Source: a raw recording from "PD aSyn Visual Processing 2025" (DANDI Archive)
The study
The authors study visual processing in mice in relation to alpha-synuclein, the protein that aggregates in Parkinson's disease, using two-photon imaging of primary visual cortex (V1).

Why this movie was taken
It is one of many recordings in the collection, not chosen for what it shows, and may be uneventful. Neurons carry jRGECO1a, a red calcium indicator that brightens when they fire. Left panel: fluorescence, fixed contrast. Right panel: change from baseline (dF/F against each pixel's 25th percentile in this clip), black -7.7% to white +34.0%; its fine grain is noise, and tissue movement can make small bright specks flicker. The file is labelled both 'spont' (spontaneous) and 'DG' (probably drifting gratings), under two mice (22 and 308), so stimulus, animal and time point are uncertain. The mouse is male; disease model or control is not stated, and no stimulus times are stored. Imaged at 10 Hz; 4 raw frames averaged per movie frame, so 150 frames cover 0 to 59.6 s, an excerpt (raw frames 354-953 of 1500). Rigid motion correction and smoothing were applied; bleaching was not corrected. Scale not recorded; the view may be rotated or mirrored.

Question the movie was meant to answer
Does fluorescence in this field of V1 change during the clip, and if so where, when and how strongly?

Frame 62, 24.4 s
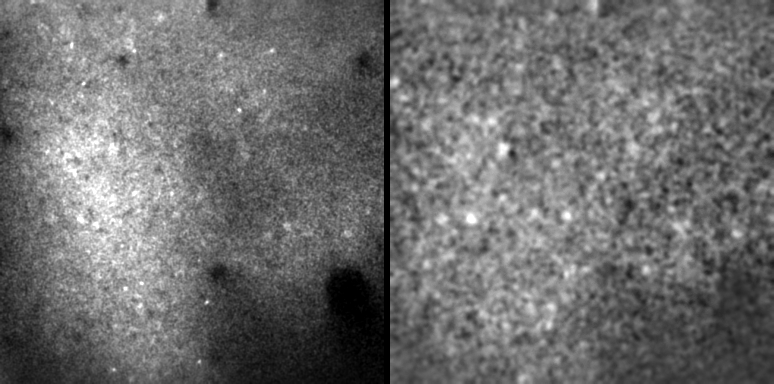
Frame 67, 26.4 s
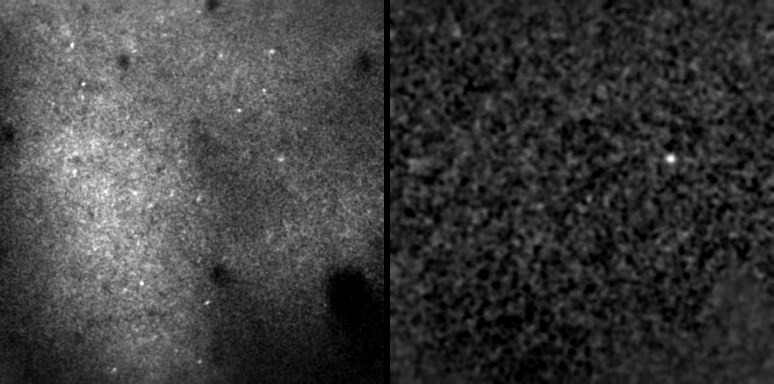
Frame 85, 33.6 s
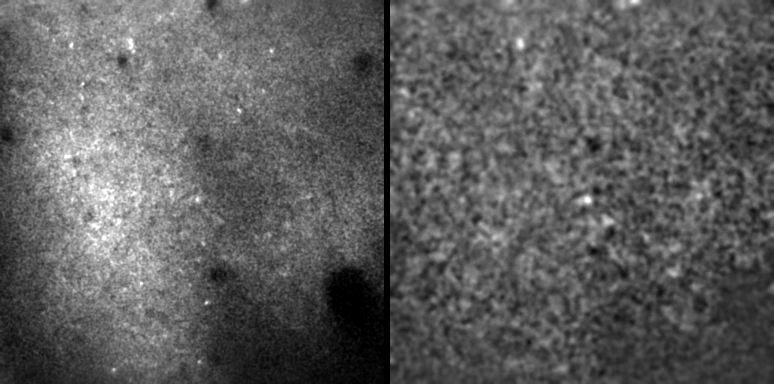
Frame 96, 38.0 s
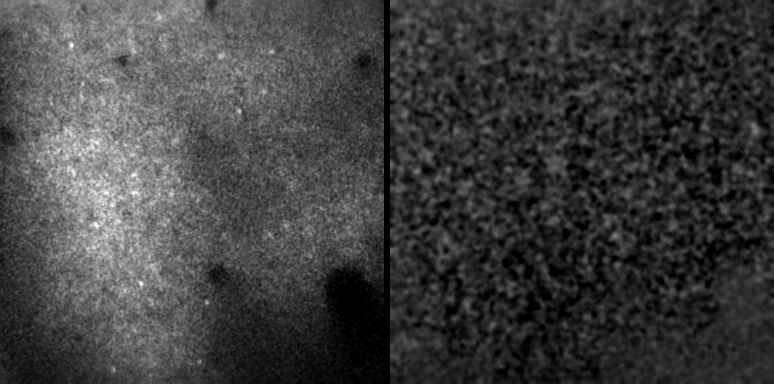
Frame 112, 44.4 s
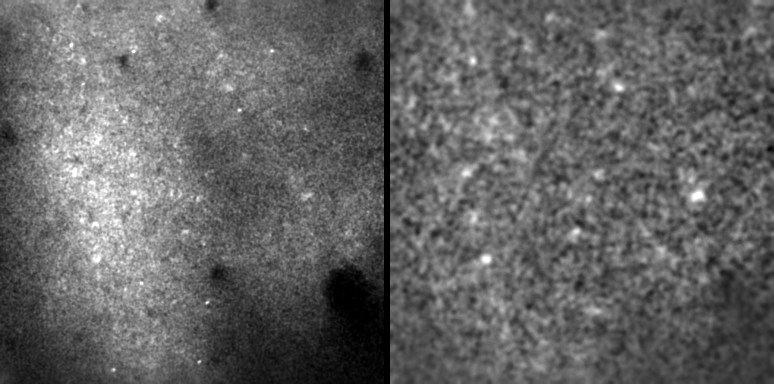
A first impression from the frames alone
A single upper-edge neuron appears to lock to the 4.0 s cycle, and only from about 24 s onward. Seen in frames: the same position is lit or traceable at 25.2, 28.8, 37.2, 40.8, 49.2, 52.8 (faint), 56.4 and 57.6 s. Nearly all of these fall 0.4-1.6 s after a multiple of 4.0 s. It is not evident in most off-phase sheet frames (26.4, 27.2, 30.4, 34.0, 35.6, 42.4, 47.6, 50.8, 55.2 s). It is also missing from early phase-matched frames (4.8, 8.4, 16.8, 20.4 s), although it shows once off-phase at 3.2 s. The notes described these upper-edge responses separately and did not link them as one cell. Its responses last about a second or more, longer than most cells, and it has no visible dark nucleus. Inference: it may be a stimulus-driven cell with a prolonged response, possibly an interneuron, whose coupling to the cycle grew during the clip through adaptation, arousal or a change in stimulus. If real, one cell would carry the hidden timing much better than the neuropil does.

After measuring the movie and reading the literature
One V1 cell follows a 4-second rhythm
One brain cell at the top of the picture brightens early in a repeating 4-second cycle, in 1 of the first 6 cycles and all of the last 9, but it is one of 22 of 111 spots keeping this time, and its increase over the minute is no larger than chance would give somewhere among so many spots.

The claim that this cell joins the rhythm at 24 s does not hold up. It responded strongly in phase at 12.4-14.0 s, between the sampled stills. The later strengthening, striking by eye, ranks 11 of 111 ROIs when standardised, with a family-wise p of 0.997. The needed tests, on the other 900 raw frames and a stimulus log, could not be run.

What is seen is a single compact source at the upper edge, flashing while the tissue moves by less than half a pixel. Ten of its thirteen onsets fall 0.4-0.8 s after a multiple of 4.0 s; three do not. It responds in phase in 1 of the first 6 cycles and 9 of the last 9 (8 of 9 with a slightly shifted centre). Neighbouring steady specks do not follow it. The reader was therefore right to join these flashes into one cell with a 4 s rhythm, and right that early coupling is weak in this excerpt.

It is not unique. In this movie 22 of 111 ROIs keep the rhythm, against 6 of 200 blank spots, and 12 share about the same phase. Against a tidy population story, phases over all ROIs are scattered, the population mean peaks elsewhere, and only half of the 22 lock without neuropil subtraction.

Both other movies carry a 4.0 s rhythm too, but there it is also present in the darkest pixels, which points to stray screen light, and ROI locking does not exceed blank spots. They support a 4 s screen cycle in those sessions, not a repeat of this cell's behaviour. Here the vessel and dark pixels are not rhythmic, so stray light does not explain the cell. A visual stimulus is the simplest cause; that this file was recorded during gratings rather than 'spont' remains an inference.

Why later cycles are stronger is untested. Chance plus selection suffices; stimulus order or arousal could contribute. A few distant ROIs share its cycle amplitudes (5 above r=0.6), but at r=0.5 off-phase windows give nearly as many. Clipping prevents any reading of the nucleus, and its transients are only marginally long, so 'interneuron' has no footing.

Variable, shared responses of V1 neurons to repeated stimuli are well known (PMC4534383), as is their change with running (PMC5030095). Nothing new is left. The averaging cannot have made the cell's rhythm, but the 60 s excerpt could by itself have suggested a beginning.

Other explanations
For the rhythm:
1. Stray screen light or scanner artefact making the cell's rhythm: about 5%. Stray light is likely in the two other movies, but here dark pixels and vessel are not rhythmic and the source is cell-sized.
2. Motion: under 3%. Shifts at most 0.4 px with no 0.25 Hz peak.
3. Spontaneous 4 s rhythm without a stimulus (the 'spont' label): about 15%. Against: sharp line at 0.25 Hz with harmonics.
4. Aliased breathing from 4-frame averaging: about 2%.

For the stronger later responses, given the main explanation:
a. Selection plus ordinary variation and sparse stills: about 65%. For: family-wise p=0.997, rank 11 of 111. Against: Spearman 0.66, p=0.007 and free change-point p=0.019 in this cell alone.
b. Stimulus order, preferred directions coming later: about 20%. For: strong cycles at 12, 24, 36, 48 s, 3-cycle pattern p=0.001 after detrending, one of five periods tried. Against: equally strong at 56 s, no population repeat.
c. Arousal, gain or sensitisation: about 15%. For: 5 distant ROIs share its cycle amplitudes above r=0.6 (1.1 expected, p=0.012), against 2, 1 and 0 in the three non-overlapping off-phase windows. Against: at r>0.5 it is 7 against 5, 6 and 3, barely different; neuropil onset does not rise; no behaviour data.
Interneuron identity: cannot be judged.

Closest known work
Nearest, opened: PMC4534383 (passages). Repeated stimuli in V1 of anaesthetised cats and quietly awake mice give variable responses, with variability shared across neurons as a gain and an offset. Same: a repeatedly driven V1 neuron with large cycle-to-cycle changes. Differs: spikes, known stimuli, many repeats. Left as new here: nothing established.
PMC5030095 (passages): running raises grating responses in excitatory, VIP, SST and PV cells of mouse V1. Differs: running was measured there and is unknown here.
PMC5519560 (passages): neuropil responses to gratings are more reliable than neighbouring cells. It bears on the claim that one cell carries the timing better; here the cell has the larger 0.25 Hz fraction, but it was hand-picked.
PMC8643497 (passages): alpha-synuclein fibril mice, somatosensory cortex, raised activity and synchrony. Differs: area, no gratings; this mouse's treatment is unknown.
PMC6971207 (abstract only): stimulus-selective plasticity over days.

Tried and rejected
- Common stimulus timetable across the three movies: my first reading of the ROI phases; dropped. Field phases disagree, and ROI locking in the other two is not above blank spots. Anti-phase ROIs there may be neuropil subtraction turning a weaker field rhythm upside down.
- Control-frequency check: clean in the main movie (0-1 ROIs) but not in rec_16219869 (6 of 203 at 0.317 Hz).
- Neuropil contamination of the target: profile stable for disc radius 3-5 px and neuropil weight 0, 0.7, 1. Over all ROIs subtraction matters: without it 35 of 200 blank spots lock in the main movie, with it 6.
- Whole-field brightness explaining the rise: rejected, residual Spearman 0.66.
- General rise: rejected, 12 of 111 ROIs rise and 5 fall at |rho|>0.5.
- Repeats of 2, 4, 5 cycles: nothing; 3 and 6 only after detrending.
- Shape for cell type: unusable because of clipping.
- Processing: averaging 4 raw frames makes 4.0 s exactly 10 movie frames, which blurs onset to 0.4 s but cannot make a cell-sized source flash. The excerpt (raw frames 354-953 of 1500) could by itself create an apparent 'start'. Rigid correction and smoothing are not a likely source; the display maximum clips peaks.

